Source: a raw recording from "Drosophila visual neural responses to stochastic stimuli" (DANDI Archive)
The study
The authors imaged motion-detection neurons in the optic lobe of living flies viewing visual stimuli, and altered ion channel expression in single cell types to ask how input timing sets the speed tuning of motion detection. T4 (light edges) and T5 (dark edges) are direction-selective; T4 receives excitation from Mi1 and Tm3 and inhibition from Mi4 and CT1.

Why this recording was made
One of many across genotypes and flies. Its label (T4T5_GC6f_TNT) suggests a genetic control: tetanus toxin transgene with no target cell type. The fly is female. T4 and T5 express GCaMP6f (brighter as calcium rises), imaged by two-photon at 930 nm. Left: fluorescence, fixed contrast. Right: dF/F against each pixel's 25th percentile in this clip, black -66.2% to white +474.6%. The clip covers 0 to 59.69 s (195 frames, each averaging 4 raw frames; raw frames 1-780 of 12762), assuming 13 Hz; a header says 3 Hz, taken as an error. Stimulus content and times and the scale are not stored. Frames appear already motion-corrected (possible black margins and jumps), with 1 px smoothing; no bleaching correction. Stripes or uniform flicker are probably stray stimulus light. Not chosen for its content; may be uneventful.

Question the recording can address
Does T4/T5 fluorescence change during this opening minute, and if so where and when?

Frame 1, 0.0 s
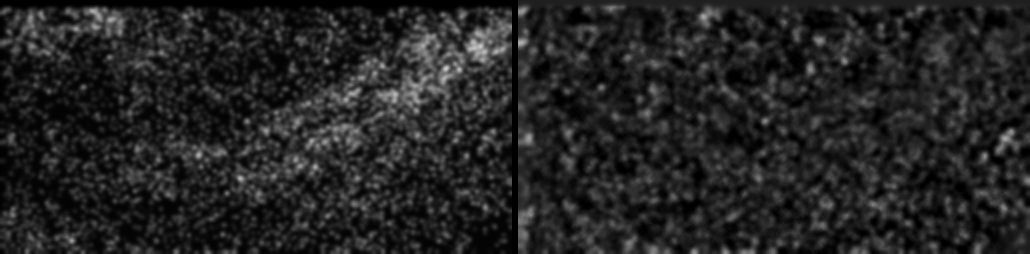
T4 and T5 neurons are the fly's first strongly direction-selective cells, and here they report their calcium through GCaMP6f. T4 dendrites lie in the medulla, where excitation from Mi1 and Tm3 and inhibition from Mi4 and CT1 arrive from neighbouring points in visual space with different delays. T5 dendrites compute dark-edge motion in the lobula. Both send axons to the lobula plate, where, from other work, four layers each carry one preferred direction. The wider study alters ion channels in single cell types to test how input timing sets speed tuning. This fly is probably a control, its toxin transgene having no driver, so its circuit should work normally.

At this moment, the labelled neurites emit weak baseline fluorescence, concentrated in an oblique band that seems split lengthwise into two strands, with a smaller separate patch. The band is probably layered neuropil packed with T4/T5 processes, perhaps lobula plate, but the frame cannot settle which. No population response is evident: dF/F is mostly speckle that does not follow the band, and the enlarged region shows only scattered grains, as expected from few photons. A small brighter cluster at one edge of the field could be local activity or noise; only persistence would tell. Whether a stimulus is on is unknown.

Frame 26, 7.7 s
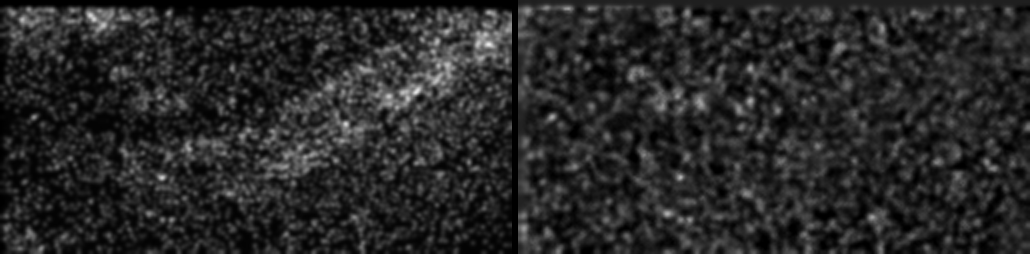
The T4 and T5 population stays near resting calcium over these eight seconds. The oblique band and the separate patch keep their place and roughly their brightness, so this pattern mostly shows where labelled neurites are dense. No dF/F rise spreads along the band or picks out one strand, as might be expected if motion drove many cells sharing a preferred direction. The diffuse background, probably stray stimulus light, is flat until about 7 s and only begins to creep up in the last half second. The screen was therefore probably unchanging, which leaves little to report for cells that answer to moving brightness increments (T4) and decrements (T5) [PMC5582866].

The cluster at the edge of the field at 0.0 s is gone by 1.2 s, so it was noise or at most a very brief transient. A spot at the band's outer end looks brighter at 6.5 s and remains faintly visible at 7.7 s, but its dF/F barely exceeds the speckle. At 7.7 s a faint dF/F cluster appears in the dim tissue between patch and band; it could be a few neurites becoming active or photon noise, and needs to persist to count.

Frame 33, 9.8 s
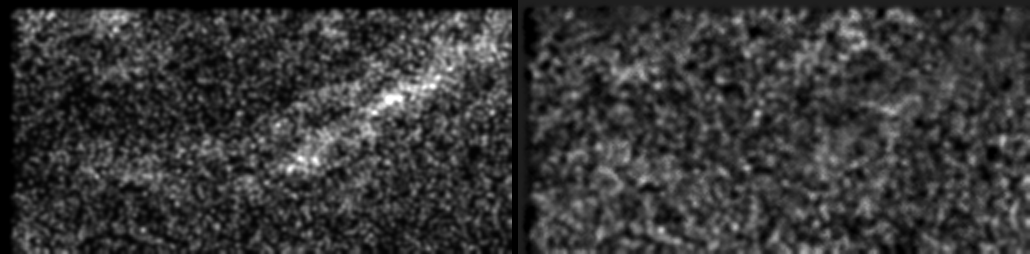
A few T4 or T5 neurites on the band's lower strand switch on: two small groups, one at its inner end and one halfway along, roughly double their calcium signal from about 8.0–8.3 s and stay raised to 9.8 s. Once the diffuse background is taken away, the inner-end group climbs to two to three times its resting level by 9.5 s; both groups sag near 9.2 s and recover together. The dF/F map understates this, because these neurites already have a bright baseline. The tissue hardly moves in its plane, so lateral movement is an unlikely cause, though a focus change cannot be fully excluded.

The background itself rises by about half, equally over labelled and dim tissue, which calcium in T4 and T5 would not do; stray light from a brightening screen would. The cells are probably answering that change, perhaps a light edge entering their view. At 9.5 s a separate cluster appears in dim tissue well inward of the band and has mostly faded there by 9.8 s, so a second set of neurites may be joining. The cluster noted at 7.7 s is gone by 8.3 s and does not count.

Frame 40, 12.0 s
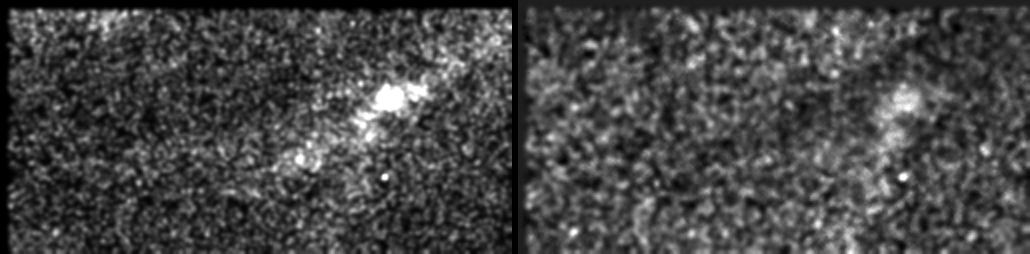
T4 or T5 neurites now produce a calcium response that travels outward across the tissue. At 10.2 s, GCaMP6f brightens in dim tissue beyond the band's inner end and in a second spot near the separate patch. The inner group slides toward the band by 10.5 s, while the spot near the patch stays put and is dark by 10.8 s. By 11.1 s the lower strand's inner end lights up, activity broadens along the strand at 11.4 s, and by 12.0 s it is strong halfway along the band while the earlier sites fade. The cluster at 9.5 s lies on the same path and was probably its start. The lower-strand groups active since 8 s dim just before the wave arrives and then fire again, more strongly, so two sets of neurites, or two phases of drive, overlap there.

Neighbouring T4 and T5 cells view neighbouring points in space, so an edge sweeping across the eye would recruit them in this order. The stray light keeps rising through the whole advance, as expected if a bright edge is filling the screen; that would favour T4, although T4 and T5 cannot be separated here. The isolated dot below the band at 12.0 s appears once and is probably noise.

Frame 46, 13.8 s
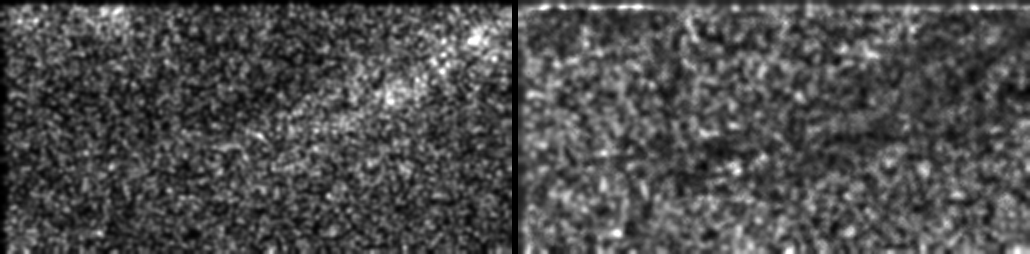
The T4/T5 response stops advancing, holds its peak and then fades. The active neurites halfway along the band stay near three times their resting signal from 12.0 to 12.9 s. The inner-end group, which the wave passed first, is back at rest by about 12.6 s. The main site falls to half its peak rise between 12.9 and 13.5 s and returns to rest near 14.2–14.5 s. The inner side quieting first fits cells recruited in sequence, and a half-second decline is plausible for calcium clearance and GCaMP6f decay once an edge has left these cells' receptive fields.

The stray light stops climbing at about 13 s, just as the response winds down, so the drive to these cells probably ended with the change on the screen. A spot at the band's outer end is brighter at 13.8 s, in line with the wave's path, but it barely exceeds the noise, so continued travel is unproven. The band looks dark in dF/F because added stray light is a smaller fraction of its bright baseline, not because the neurons are inhibited. The isolated dot vanished by 12.3 s, supporting noise.

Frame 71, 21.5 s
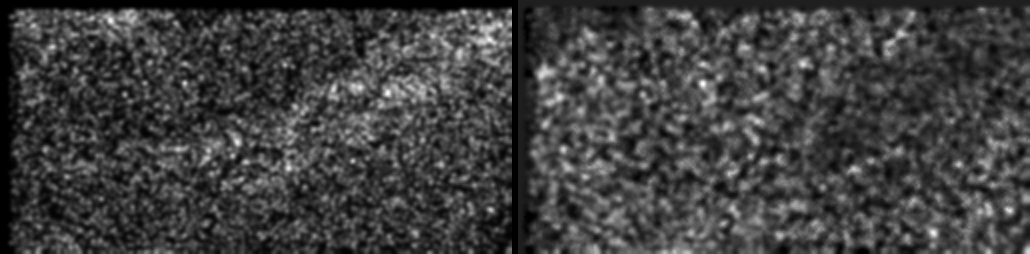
The T4 and T5 population returns to resting calcium and mostly stays there: no second clear travelling response appears in these eight seconds. GCaMP6f still outlines the oblique band and separate patch, and the sites active at 8–14 s do not relight. A wave lasting about three seconds should have shown, though a brief single-cell transient could be missed. Meanwhile the stray light stays high and steady until about 20.5 s and then begins to fall. The neurons are therefore quiet under a bright but unchanging screen, which fits cells that answer to moving brightness changes rather than to brightness itself, and makes the earlier response look like a reply to the light's rise.

The spot at the band's outer end is gone by 15.1 s and faintly back at 19.1 s without a dF/F rise, so it does not support continued travel. Neurites midway along the band look brighter at 20.3 s, and its inner end at 21.5 s, again without a gain clear of noise; renewed activity would need to persist or advance.

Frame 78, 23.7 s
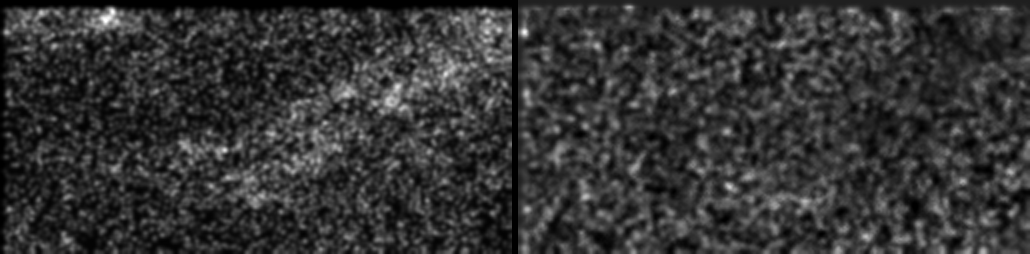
The T4 and T5 population stays close to resting calcium while the stray light falls steadily, but a faint response may be starting. From 22.2 to 22.8 s, neurites in dim tissue well inward of the band, near where the 10 s wave began, rise above their own noise; by 23.7 s the weak gain lies under the lower strand's inner end. Each step is small, so noise remains possible, yet the order repeats the first wave's outward path. A dark edge crossing the eye would lower the stray light and could drive T5 cells in this sequence.

The inner-end brightening at 21.5 s is largely gone by 21.8 s and does not belong to this advance. A streak on the band's outer half at 23.1 s and the patch's bright spot at 23.7 s have no clear gain, so they more likely reflect dense labelling and photon noise than calcium entry. The diffuse background falls alike over labelled and dim tissue, so it is loss of stray light and not inhibition of the neurons.

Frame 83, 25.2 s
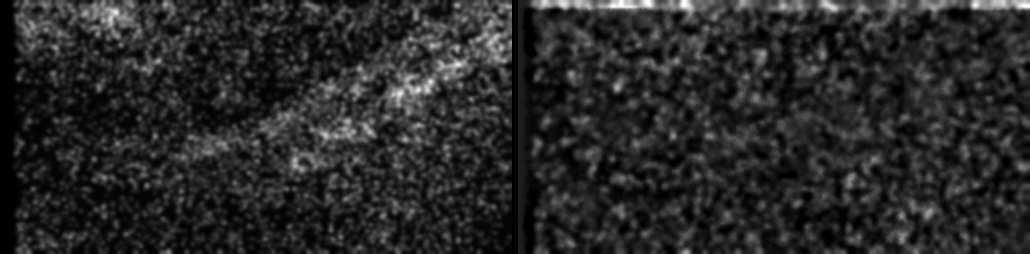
A weak calcium response moves outward along the lower strand, following the first wave's path. The gain under the strand's inner end at 23.7 s is joined at 24.0–24.3 s by neurites farther out, which reach about twice their resting signal, and by 24.9–25.2 s the raised patch lies farther out still and is fading. It is far fainter than the 10–13 s wave and is nearly lost in the dF/F speckle, but the order and the speed match that wave, which noise would seldom mimic.

The stray light is falling meanwhile, so this time the screen is probably darkening. A dark edge moving the same way as the earlier light edge would explain a repeat of the path, and the responding cells would then probably be T5; labels that separate T4 from T5 would be needed to show it. The anatomy is clear by 25.2 s: a thin, smooth upper strand reaches inward beyond a patchier lower strand, and the two may be separate layers of neuropil. The bright dF/F strip at the field's edge is exposed margin, not active cells.

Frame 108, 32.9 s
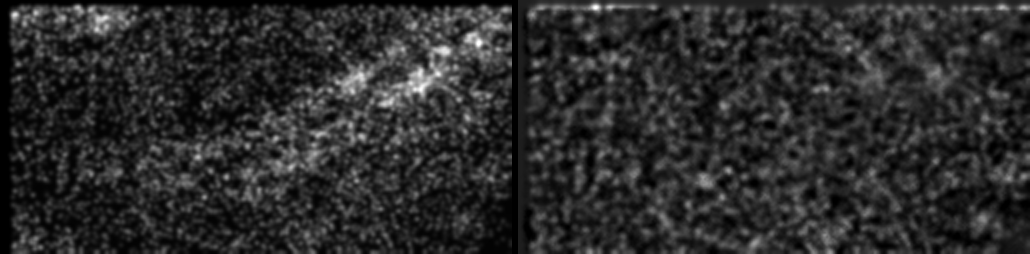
The T4 and T5 neurons stay near resting calcium until about 32 s, then a few neurites on the band's outer half begin a new response. At 32.6–32.9 s, one clump on the upper strand reaches about twice its resting signal and a neighbouring clump on the lower strand also doubles. The gain lasts two to three successive views in fixed places, which sets it apart from the brief bright spots on the lower strand at 28.9 and 31.7 s. It looks faint in dF/F only because these neurites have a bright baseline.

This is probably local excitation of neighbouring T4 or T5 cells. The stray light was low and steady from about 26 to 31.5 s and has just started to climb, as it did when the first response began, so a light edge may be entering the field of view again. The first activity now lies in the band's outer half; no spread is visible yet, and a brief focus change is a weaker alternative because the band keeps its position.

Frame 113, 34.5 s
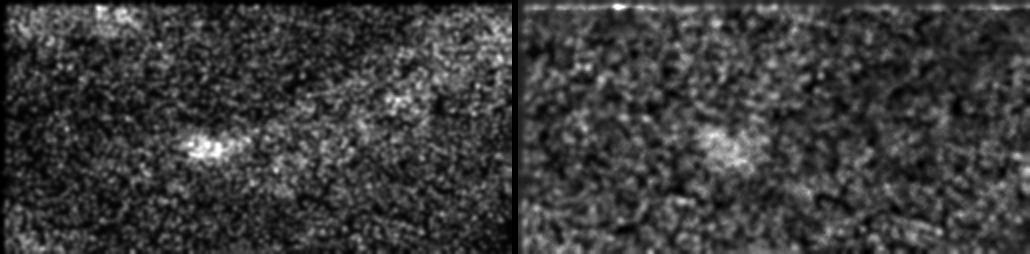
A compact group of T4 or T5 neurites near the band's inner end now shows a strong calcium rise, and it follows activity that began farther out. The outer-half clumps fade by 33.5 s, the upper strand's middle is slightly raised at 33.5–33.8 s, and the lower strand's inner end more than doubles at 33.5 s before dimming. At 34.2 s the inner end of the upper strand is already twice its resting level, and by 34.5 s it is the brightest site in the field at about four times rest, with a matching dF/F patch. This rise within two views is quick enough for GCaMP6f in neurons receiving fresh excitation.

The order, outer half first and inner end later, suggests that activity is moving inward, the reverse of the first wave, although the link through the middle is faint. The stray light climbs through the same seconds and accounts for the rising dF/F background; it does not brighten one spot, so it cannot explain the inner-end response. A bright edge crossing the eye the other way is the likeliest cause.

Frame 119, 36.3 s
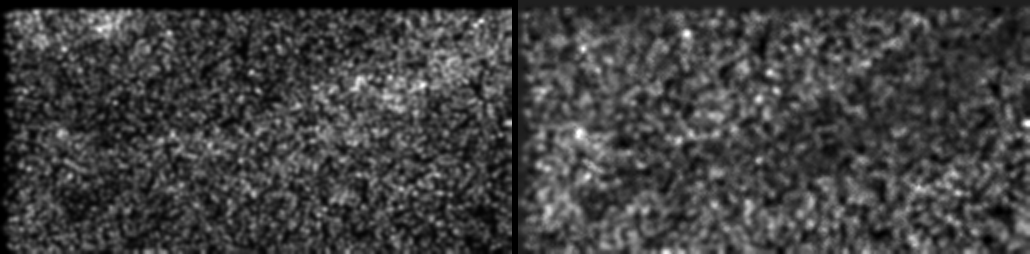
A second travelling calcium response crosses the T4/T5 neurites, in the opposite direction to the first: inward, away from the band. The active group at the band's inner end peaks at 34.8 s at about six times rest, extends into dim tissue at 35.1 s and becomes a weaker, drawn-out row at 35.4 s. By 35.7–36.0 s the inner-end site is quiet and a small cluster much farther inward has the strongest gain; by 36.3 s only a trace remains. The tissue barely moves in its plane, so displacement cannot explain the advance, which continues the order begun in the outer half near 32.6 s. The site near the separate patch also rises weakly at 35.1–35.7 s, while the wave passes the inner tissue, as it did in the first episode.

Sequential recruitment of neighbouring cells again suggests an edge sweeping across the eye, now probably moving the other way, and the stray light is still rising, as a bright edge would make it. The activity follows the inward continuation of the upper strand, whereas the earlier wave used the lower one. In other work, T4 and T5 cells preferring front-to-back and back-to-front motion end in the adjacent lobula plate layers 1 and 2 [PMC5582866], which could explain this, but the layers are not identified here.

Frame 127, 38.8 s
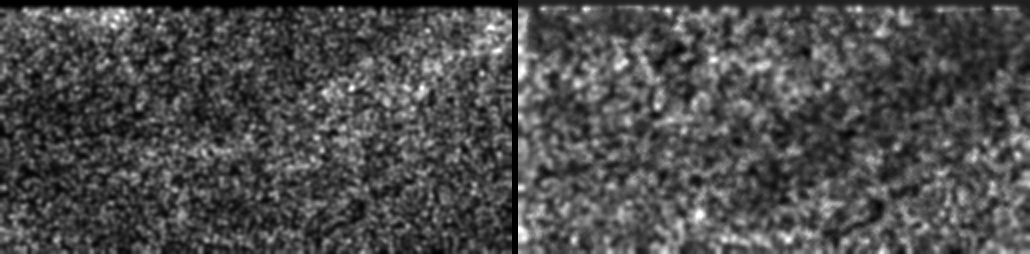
The second travelling response is over, and the T4 and T5 population is back near resting calcium. The last trace, in the far inner cluster, is nearly gone by 36.6 s, and no site along the wave's path relights. From the first outer clumps near 32.3 s the whole episode lasted about four seconds, with roughly two seconds of strong activity, and the neurites show no lasting calcium rise after it. Brief recruitment of each cell by a passing edge would leave this pattern. The stray light creeps up a little further and levels off by about 38.5 s, so the screen probably stayed bright after the edge had left the imaged receptive fields.

At 37.5 s GCaMP6f outlines a thin strand running inward from the band, without a clear gain. This supports the earlier suggestion that the wave followed an existing tract or layer of labelled neurites. The brighter clump on the band at 37.5 s and its outer end at 38.8 s also lack clear gains, so noise or a small focus change explains them better. Two small dF/F spots in dim tissue at 37.2 s vanish by 37.5 s, too briefly to count.

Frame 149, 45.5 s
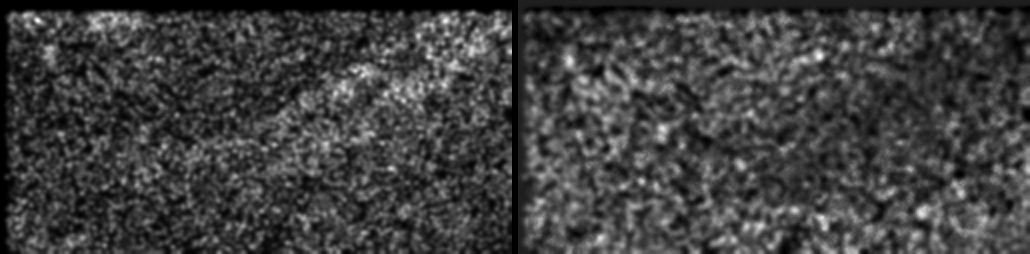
The T4 and T5 population stays near resting calcium for these seven seconds, and no third travelling response appears. GCaMP6f keeps outlining the two-stranded band and the patch, but the paths of both earlier waves stay within the noise. The stray light holds a high plateau until about 44.5 s and then starts to fall. As in the first bright plateau, the cells are silent while the screen is probably bright and unchanging, which fits excitation arriving only while an edge passes, and is harder to explain by spontaneous activity.

At 42.2 s the inward continuation of the upper strand looks brighter but shows no dF/F rise, so focus or noise is the likelier cause. Two tiny spots on the band at 43.4 s do have dF/F counterparts, but both are gone by 44.3 s without spreading. A small spot beside the patch at 45.5 s also matches in dF/F; it needs to persist or advance to count as calcium entry.

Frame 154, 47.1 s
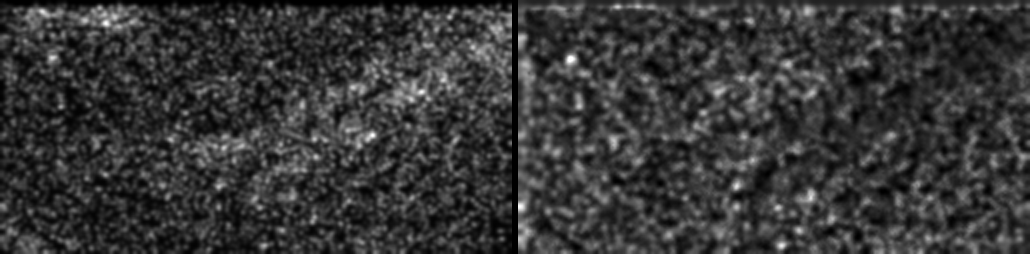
The T4 and T5 population stays near resting calcium while the stray light falls, with one faint candidate response. The inward continuation of the upper strand, on the second wave's path, rises at 46.5–47.1 s to about twice its resting level. Such a gain is small, and no orderly advance is clear yet, so noise or a slight focus change remains possible. If real, a dark edge crossing the eye, and T5 cells answering it, would be the natural explanation, since the screen is probably darkening. A small clump that brightens on the lower strand at 47.1 s has no gain clear of the noise.

The small site beside the patch, left open at 45.5 s, flickers on and off and is bright again in both GCaMP6f and dF/F at 47.1 s. Averaged over its neighbourhood it rises only two to three times its own noise, and it neither spreads nor advances. One neurite producing brief transients is possible, but noise or a fine process moving in and out of focus is at least as likely.

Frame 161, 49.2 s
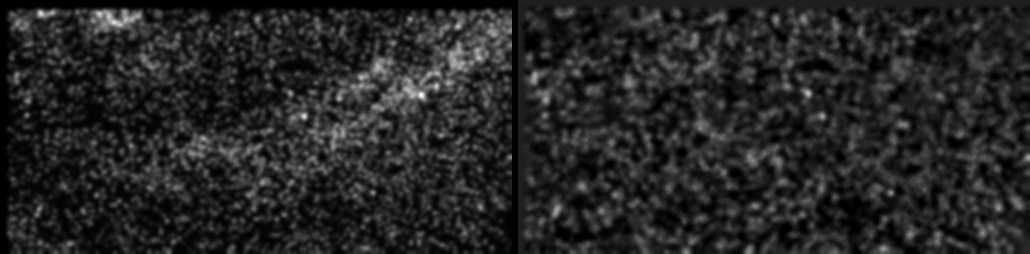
The T4 and T5 population stays near resting calcium for these two seconds, and no clear third travelling response starts. The faint rise on the inward continuation of the upper strand ebbs by 47.7 s, returns briefly at 48.6 s and has weak echoes farther inward at 48.3–48.6 s. An inward advance like the second wave's is therefore possible but unproven. GCaMP6f separates the band into two clear strands from 47.7 to 48.9 s, and the lower strand's inner part stands out before becoming less distinct at 49.2 s, without a sustained gain. The diffuse background falls across band and dim tissue alike, which is loss of stray light rather than inhibition.

The site beside the patch goes dark by 47.4 s and shows only a weak dF/F grain at about the same place at 48.6 s, lost by 48.9 s. This barely exceeds the speckle, so repeated transients in one neurite remain possible but are not strengthened. At 49.2 s, a tiny spot at the band's upper edge matches in dF/F, but must persist to count; the brighter outer streak has no clear dF/F gain.

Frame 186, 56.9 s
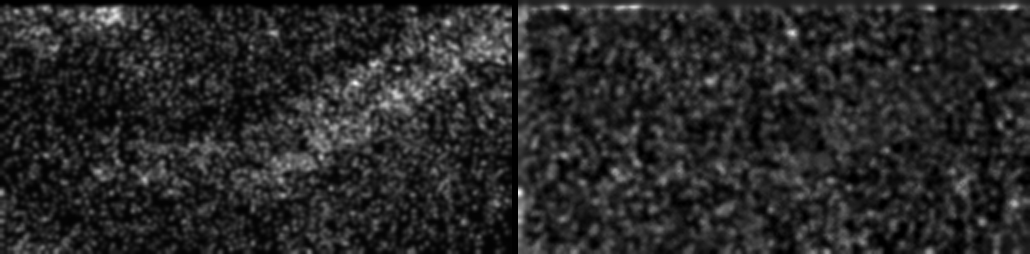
The T4 and T5 population stays near resting calcium for almost eight more seconds, and no third travelling response appears. GCaMP6f outlines both strands, most clearly at 54.5–55.7 s, where the upper one is thin and continues inward, but no gain advances clearly along either path used earlier. The stray light finishes falling at about 50 s, stays low and steady, and starts to lift only near 56 s. Silence under a steady dark screen matches the silence under the steady bright one, so these cells seem to need a change in the scene. A brief response in a few cells could still be missed.

The spot at the band's upper edge at 49.2 s is gone by 50.5 s, so it does not count. Neurites on the upper strand's outer part reach about twice rest at 50.8–51.1 s and then subside, a possible brief local response that does not travel. A sharper dot near the band's inner end at 50.5 s and another at the field's edge at 54.5 s appear only once, so noise is likelier. At 56.9 s, a small dF/F spot in dim tissue must persist to count. The site beside the patch does not clearly recur, weakening the case for repeated transients there.

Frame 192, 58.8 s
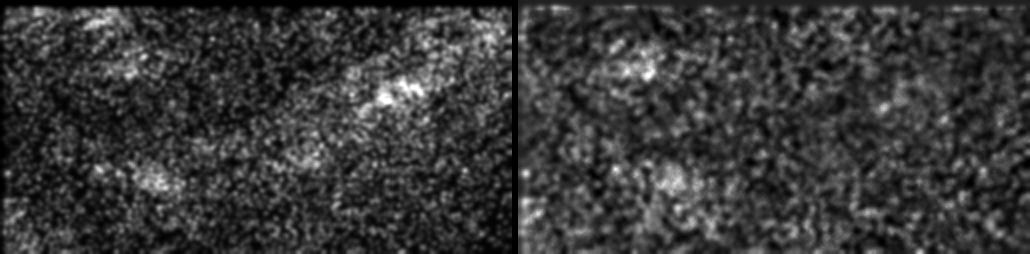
A third calcium response starts in the T4 and T5 neurites, after more than 20 s without a strong one. A clump halfway along the lower strand brightens first, to nearly twice its resting signal at 57.8 s, where the first response also showed early activity. By 58.8 s two separate groups brighten together in GCaMP6f and dF/F: one in dim tissue well inward of the band, preceded by a faint row at 58.5 s, and one beside the separate patch. Most of their rise took about a third of a second. This pairing repeats the start of the 10 s wave, so an edge may be entering the same receptive fields again and driving neurites in two regions that view the same part of space.

The stray light has been climbing since about 56.5 s, as it did at both earlier starts, and explains the higher dF/F background at 58.8 s; it is uniform, so it cannot create local groups. Movement of the inward group toward the band would show that the first wave's direction is repeating. The dim-tissue spot at 56.9 s vanished by 57.2 s, so it does not count.

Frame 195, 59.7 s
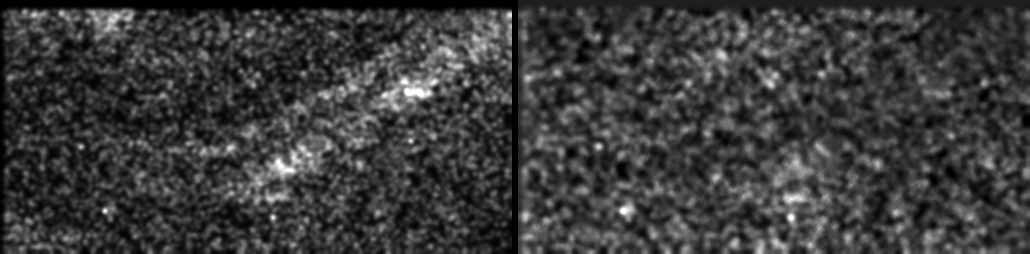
The third T4/T5 response travels outward so far, as the 10 s wave did. The group inward of the band is fainter and extends slightly toward it at 59.1 s. Diffuse clumps lie nearer the inner end of the lower strand at 59.4 s, and by 59.7 s that inner end has reached about three times rest. The delay of about a second from inner tissue to inner end matches the first wave. The clump halfway along the band stays raised at 59.1–59.7 s, so the early activity and the travelling front again overlap there. The group beside the patch mostly fades by 59.1 s without a clear advance. The isolated dots at 59.4 and 59.7 s are probably noise.

Neighbouring cells were probably recruited by a bright edge moving as in the first episode, and opposite to the second, since the stray light is rising again. Its three rises began about 24.6 s apart, each with a response during the climb, which points to a scheduled stimulus rather than spontaneous activity, although no stimulus record confirms it. The clip ends before this response's peak or end is visible.

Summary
T4 and T5 neurons detect the direction of moving light and dark edges by combining inputs with different delays from neighbouring points in space. Their GCaMP6f outlined a two-stranded band and a separate patch, probably dense labelled neuropil that these frames cannot identify. This fly is probably a control, so normal responses are expected.

The neurons were near resting calcium most of the time and responded strongly in three episodes. From about 8.0 s two groups on the lower strand switched on; from 9.5–10.2 s a wave began inward of the band, travelled outward along the lower strand, peaked midway at 12.0–12.9 s and ended by about 14.2 s. From 32.3 s clumps on the outer half brightened, then activity moved inward, peaked at the upper strand's inner end at 34.8 s and faded far inward by about 36.6 s. From 57.8 s a third response began and travelled outward, reaching the lower strand's inner end at 59.7 s, where the clip stops.

A diffuse background rose and fell evenly over labelled and dim tissue: up at about 7–13, 31.5–38 and from 56 s, down at 20.5–26 and 44.5–50 s. It behaves as stray stimulus light, not calcium. All strong responses fell in its rises, and the cells were silent on its bright and dark plateaus. Light edges sweeping across the screen, recruiting neighbouring cells in sequence, probably drove them.

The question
T4/T5 fluorescence does change: two travelling calcium responses are convincing (8.0–14.2 s, ending along the lower strand; 32.3–36.6 s, from the band's outer half inward along the upper strand), and a third is clear but cut off (57.8–59.7 s). The best evidence is at 34.8 s, about six times rest, and 12.0–12.9 s, about three times rest. While the light fell, a much weaker wave repeated the first path outward (22–25 s); a possible inward one at 46.5–49 s is unproven. The tissue stayed in place within its plane, so sideways movement cannot explain ordered travel. The dF/F map mixes in stray light and understates changes in the bright band. Four other flies of the dataset, two of them the same kind of control, show the same slow light changes and respond during the rises, which ties the timing to the protocol. The frames cannot separate T4 from T5 or show the edges themselves, and all times depend on the assumed 13 Hz.

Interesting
First, the two clear waves ran in opposite directions along different strands. In other work, T4 and T5 cells preferring front-to-back and back-to-front motion end in adjacent lobula plate layers [PMC5582866]; the strands could be those layers. I am confident of the directions but unsure of the layers. Moving edges in known directions, with layer markers, would test this.

Second, responses were strong while the light rose and faint while it fell. T4 answers moving brightness increments and T5 decrements [PMC5582866], so this plane may be dominated by responsive T4 neurites, or the dark edges may have suited its T5 cells poorly. Similar recordings in another laboratory open with light and dark edges moving in four directions to identify T4 and T5 terminals [PMC13211874], and this clip looks like such a series. The stimulus log and separate T4 and T5 drivers would settle it; confidence is moderate for the series, low for the cell types.

Third, tissue inward of the band and a site beside the patch became active together at 10.2 and 58.8 s, and the patch site rose weakly at 35.1–35.7 s, just as the inward wave passed that tissue. Two neuropil regions may view the same part of space, the patch side answering both directions. Confidence is modest, because its signal was small and brief. Receptive-field mapping at both sites, with an anatomical stack, would test it.

